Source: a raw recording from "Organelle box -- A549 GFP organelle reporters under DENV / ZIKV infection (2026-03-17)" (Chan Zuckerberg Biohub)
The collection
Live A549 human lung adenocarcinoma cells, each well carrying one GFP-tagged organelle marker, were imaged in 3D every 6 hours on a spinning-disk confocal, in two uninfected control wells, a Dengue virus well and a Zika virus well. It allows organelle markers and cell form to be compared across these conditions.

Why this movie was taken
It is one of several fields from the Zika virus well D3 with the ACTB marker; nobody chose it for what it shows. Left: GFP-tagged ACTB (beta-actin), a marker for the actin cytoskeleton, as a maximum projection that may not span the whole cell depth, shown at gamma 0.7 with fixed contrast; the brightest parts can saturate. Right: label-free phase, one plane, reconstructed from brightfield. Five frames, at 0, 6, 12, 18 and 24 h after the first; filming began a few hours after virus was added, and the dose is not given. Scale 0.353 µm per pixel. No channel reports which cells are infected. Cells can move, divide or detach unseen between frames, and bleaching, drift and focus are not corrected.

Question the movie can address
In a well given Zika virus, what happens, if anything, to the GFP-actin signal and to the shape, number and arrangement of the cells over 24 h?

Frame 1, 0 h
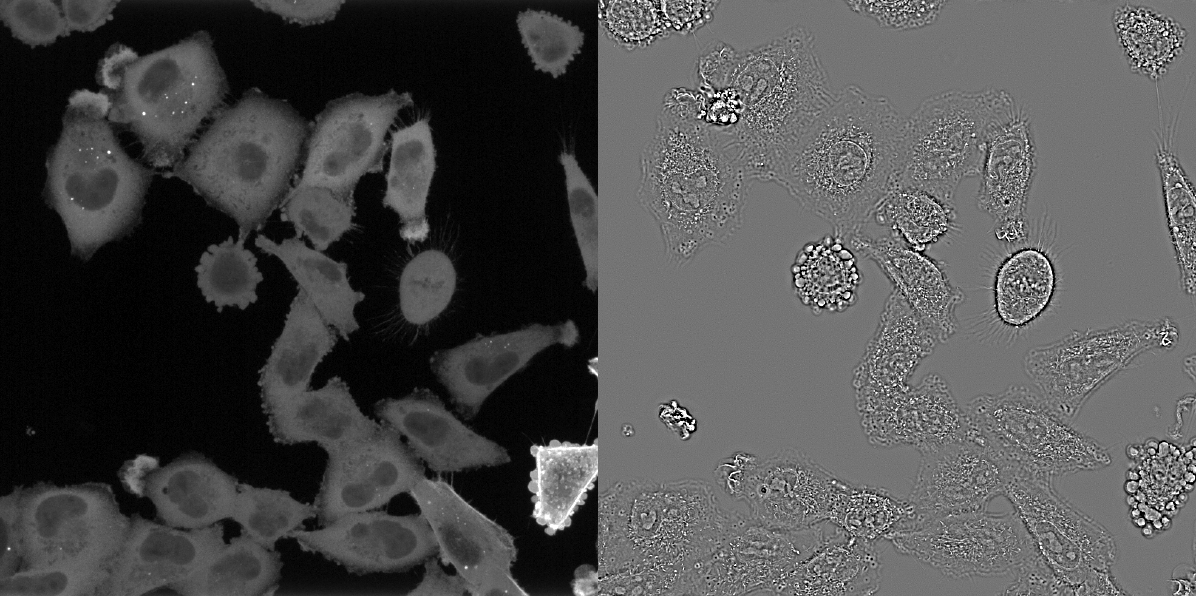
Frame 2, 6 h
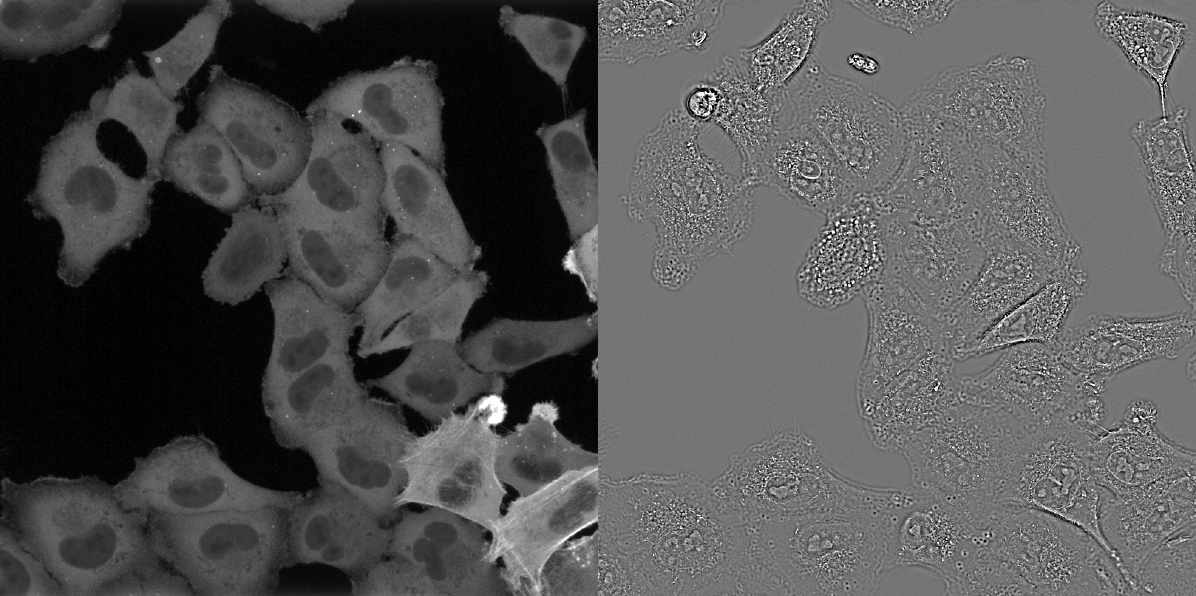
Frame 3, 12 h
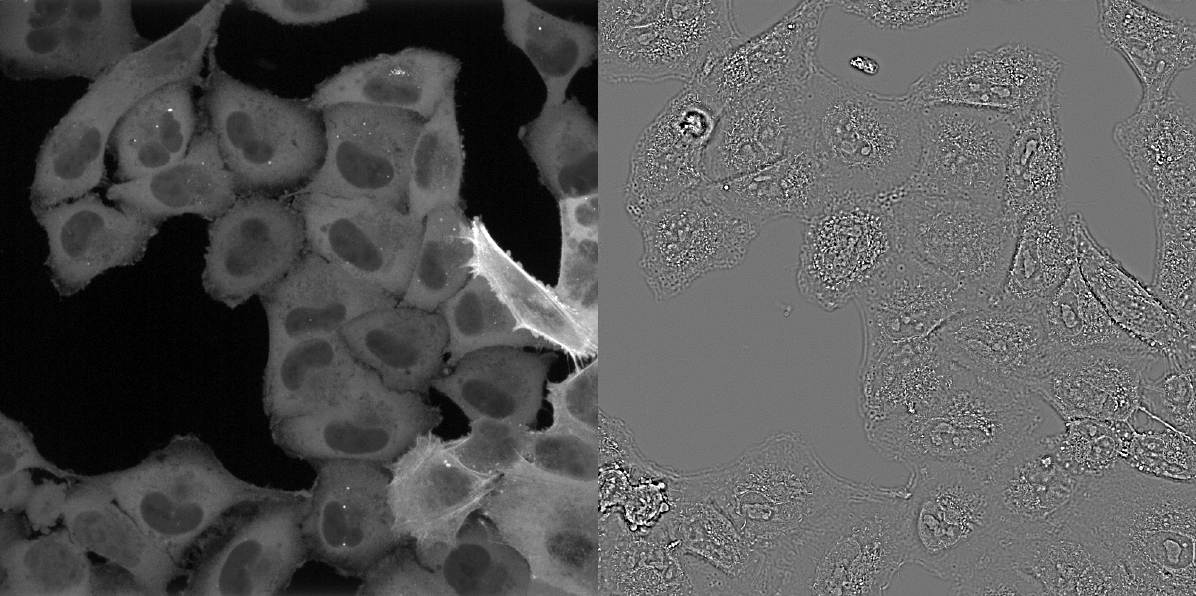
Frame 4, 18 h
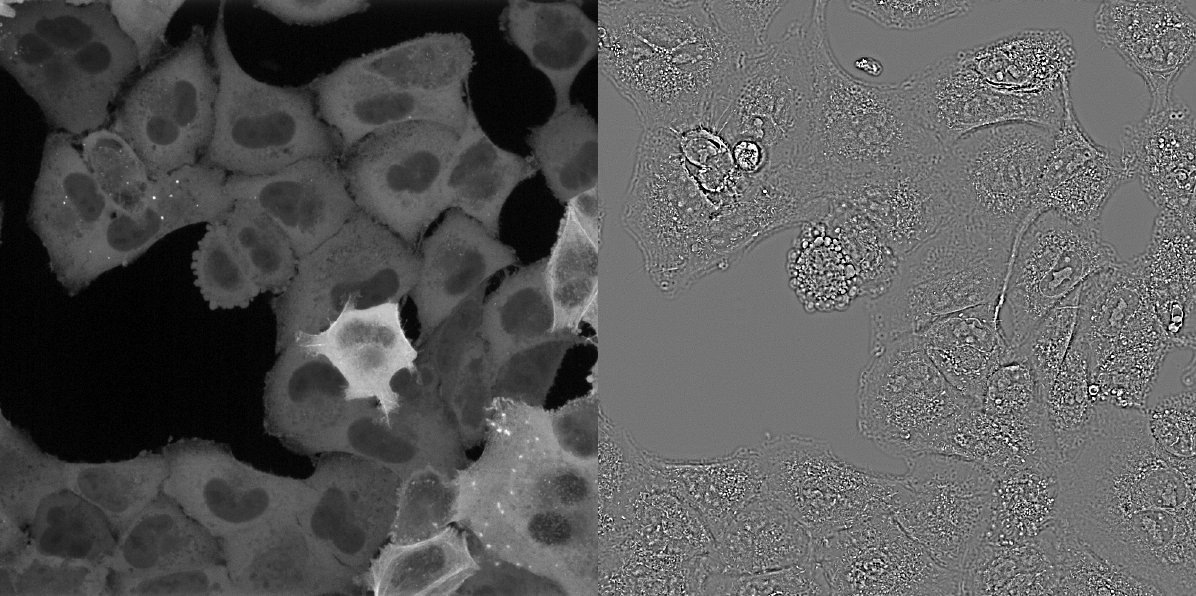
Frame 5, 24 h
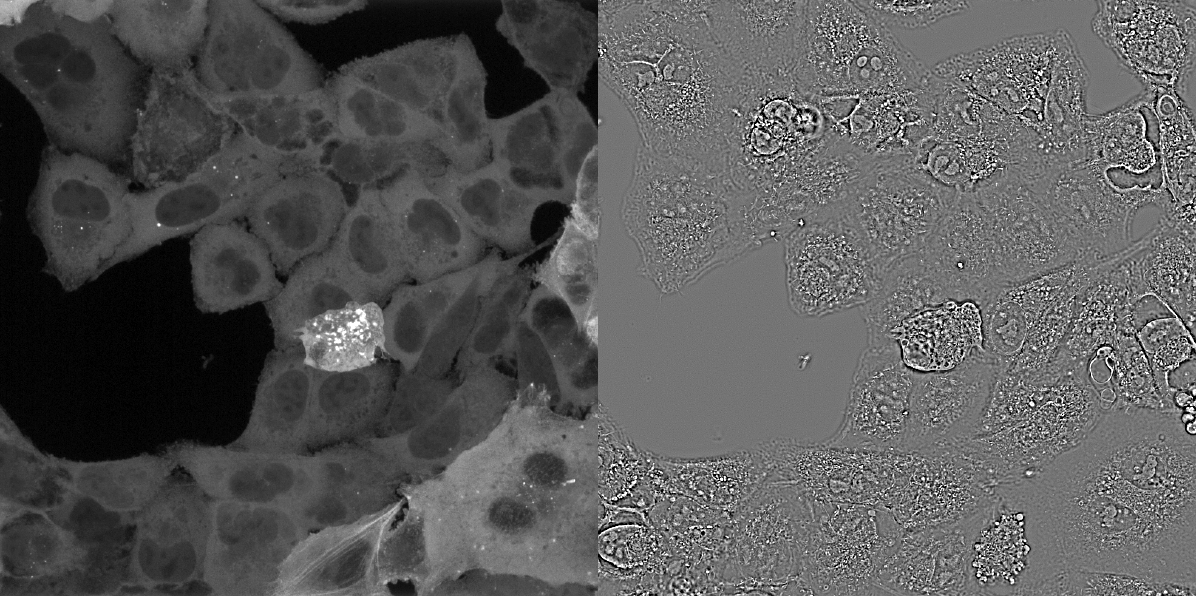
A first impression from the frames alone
Smooth, sharply outlined, often GFP-poor pockets appear in crowded cells and largely spare free-edge cells. At 24 h, crescents, branched clefts and rounded holes are concentrated where cells are tightly packed, while cells bordering the open area keep fine granular phase and even GFP-ACTB. A crescent was already present at 18 h. Known: Zika can induce ER-derived vacuoles in other cells. Inference: the spatial bias points to crowding, overlap or retraction clefts, or to a local focus of injury; infection alone would not be expected to avoid free edges. The earlier notes report that uninfected fields of similar cover rarely show pockets, so crowding alone may not suffice.

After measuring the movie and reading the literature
Zika-well cells form clear pockets, edge or not
By 24 hours some cells in a Zika-treated well hold large clear pockets (15 of 46 image tiles, against 0 of 31 uninfected), but we found no significant tendency for them to avoid free edges; what causes them is untested.

No test available here can show that the pockets are caused by virus or lie inside cells: there is one Zika well, no infection or ER marker, one phase plane and no z-stack. What can be tested is the proposed spatial rule, and it was not supported.

The pockets themselves are real. At 24 h the main field has smooth, sharply outlined crescents, domes, holes and clefts in nine marked cells. An example appears at 18 h; I saw no large one earlier, though small perinuclear ovals are ambiguous. GFP-actin was reduced in 9 of 12 sampled boxes, one of which lies among nuclei.

Per cell, the median distance to a gap was 23.5 µm against 26.6 µm for granular cell area (P=0.64, 9 cells), and in ZIKV_1 43.8 against 35.3 µm (P=0.22, 8 cells). Two looser, point-based tests leaned the first reader's way: large open areas only in main (P=0.14), and ZIKV_1 points (P=0.026), which share cells. Pockets occurred in 6 of 19 Zika tiles with open space and 9 of 27 filled tiles (P=1.0). The cell with the two largest crescents itself borders a gap. A modest bias remains possible.

Definite pockets were scored in 15 of 46 Zika tiles, 0 of 31 uninfected and 0 of 15 dengue tiles. Main (cover 0.82) and ZIKV_8 (0.78) are less covered than the controls (0.85-0.86), so crowding alone is unlikely there; without ZIKV_1 the contrast is 8 of 30 against 0 of 31. ZIKV_1 (0.93) has no matched control. Including doubtful tiles gives 19/46, 2/31 and 3/15.

Several measurements weaken a Zika-specific reading. Interior phase contrast rose from 6 to 24 h in all three Zika fields and fell in both controls, but also rose slightly with dengue, and the main field hardly differed from its 0 h value. An automatic detector that missed visible pockets gave similar 24 h counts for dengue and Zika.

The leading account remains late vacuolation associated with infection, about 55%. Vacuolation of ER origin under Zika is published in other cells (PMC9555206, the nearest paper I opened, and PMC6971992). The primary paper could not be opened. One ZIKV_1 cell shows a granular core in a lucent ring within a GFP shell, favouring an intracellular lumen in that cell only.

The GFP maximum projection can fill lumens or make overlapping cells look like one shell; single-plane phase walls cannot arise from it. Six-hour gaps hide how pockets form. Z-stacks with ER and viral markers would decide.

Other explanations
The probabilities are for the main cause of most pockets.
Intercellular clefts or overlapping cells (15%): branched clefts and bands fit; lumen GFP could come from cells above or below. Shell-and-core cells argue against it for all. Only z-stacks decide.
Well, position, local injury or light effect (15%): one Zika well only. Light-dependent perinuclear vacuoles exist (PMC7917763, opening only). Identically formatted control fields had 0/31 pocket tiles, against light alone.
Crowding alone (7%): filled uninfected tiles 0/16 and no density effect within Zika tiles. For it: ZIKV_1, the densest field (cover 0.93 at 24 h), has most pocket tiles and no control of equal cover (controls 0.85-0.86).
Cell-in-cell engulfment (5%): a rounded granular body in a crescent lumen fits; no separate host nucleus was established, not excluded.
Projection, focus or excerpt artefact (3%): the phase walls come from one plane, so projection cannot create them, and 9/12 boxes also show lower GFP.

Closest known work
PMC9555206 (nearest opened; passages read): Zika-induced vacuoles in neural progenitors, more at 72 h, reduced by heparin; attributes ER-derived massive vacuolation and paraptosis-like death in HeLa, fibroblasts and astrocytes to Monel et al. 2017. Same: vacuoles under Zika. Differs: cell type, time, electron microscopy.
Monel et al. 2017, PMC5470047: tried, not in the open collection; known only second-hand.
PMC6971992 (passages read): review of Zika ER vacuolation. No edge or density test in passages read.
PMC5850402 (passages read): live Zika reporter in A549; no vacuole match in passages requested.
PMC13288479 (passages read): Zika and West Nile in A549, asymmetric replication clusters by 24 h; no match for these pockets in passages read.
PMC10754076 (opening only): ER gathered into perinuclear replication compartments; not clear pockets.
Left as new: A549 time-lapse with GFP-actin, a null test of edge-sparing, and perhaps the core-in-shell form.

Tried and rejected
Automatic smooth-pocket detector: missed obvious domes and clefts and marked ordinary smooth cytoplasm, so it cannot settle frequency; its results, which went against Zika specificity, are given under best_explanation. Long-bright-wall detector: near zero even where walls are plain, so its null result does not count. A check printed nothing through a script error. A free-space GFP value in a check included cells and was replaced by background grey 4. Tiles were shuffled, but I had already seen the 24 h fields and tiles contain recognisable cells: only partly blind. Nine doubtful tiles (3 dengue, 2 ZIKV_8, 2 ZIKV_1, 1 per uninfected field) were not counted as definite. Pockets in ZIKV_1 were marked incompletely. Early frames were inspected by eye, not scored blind.

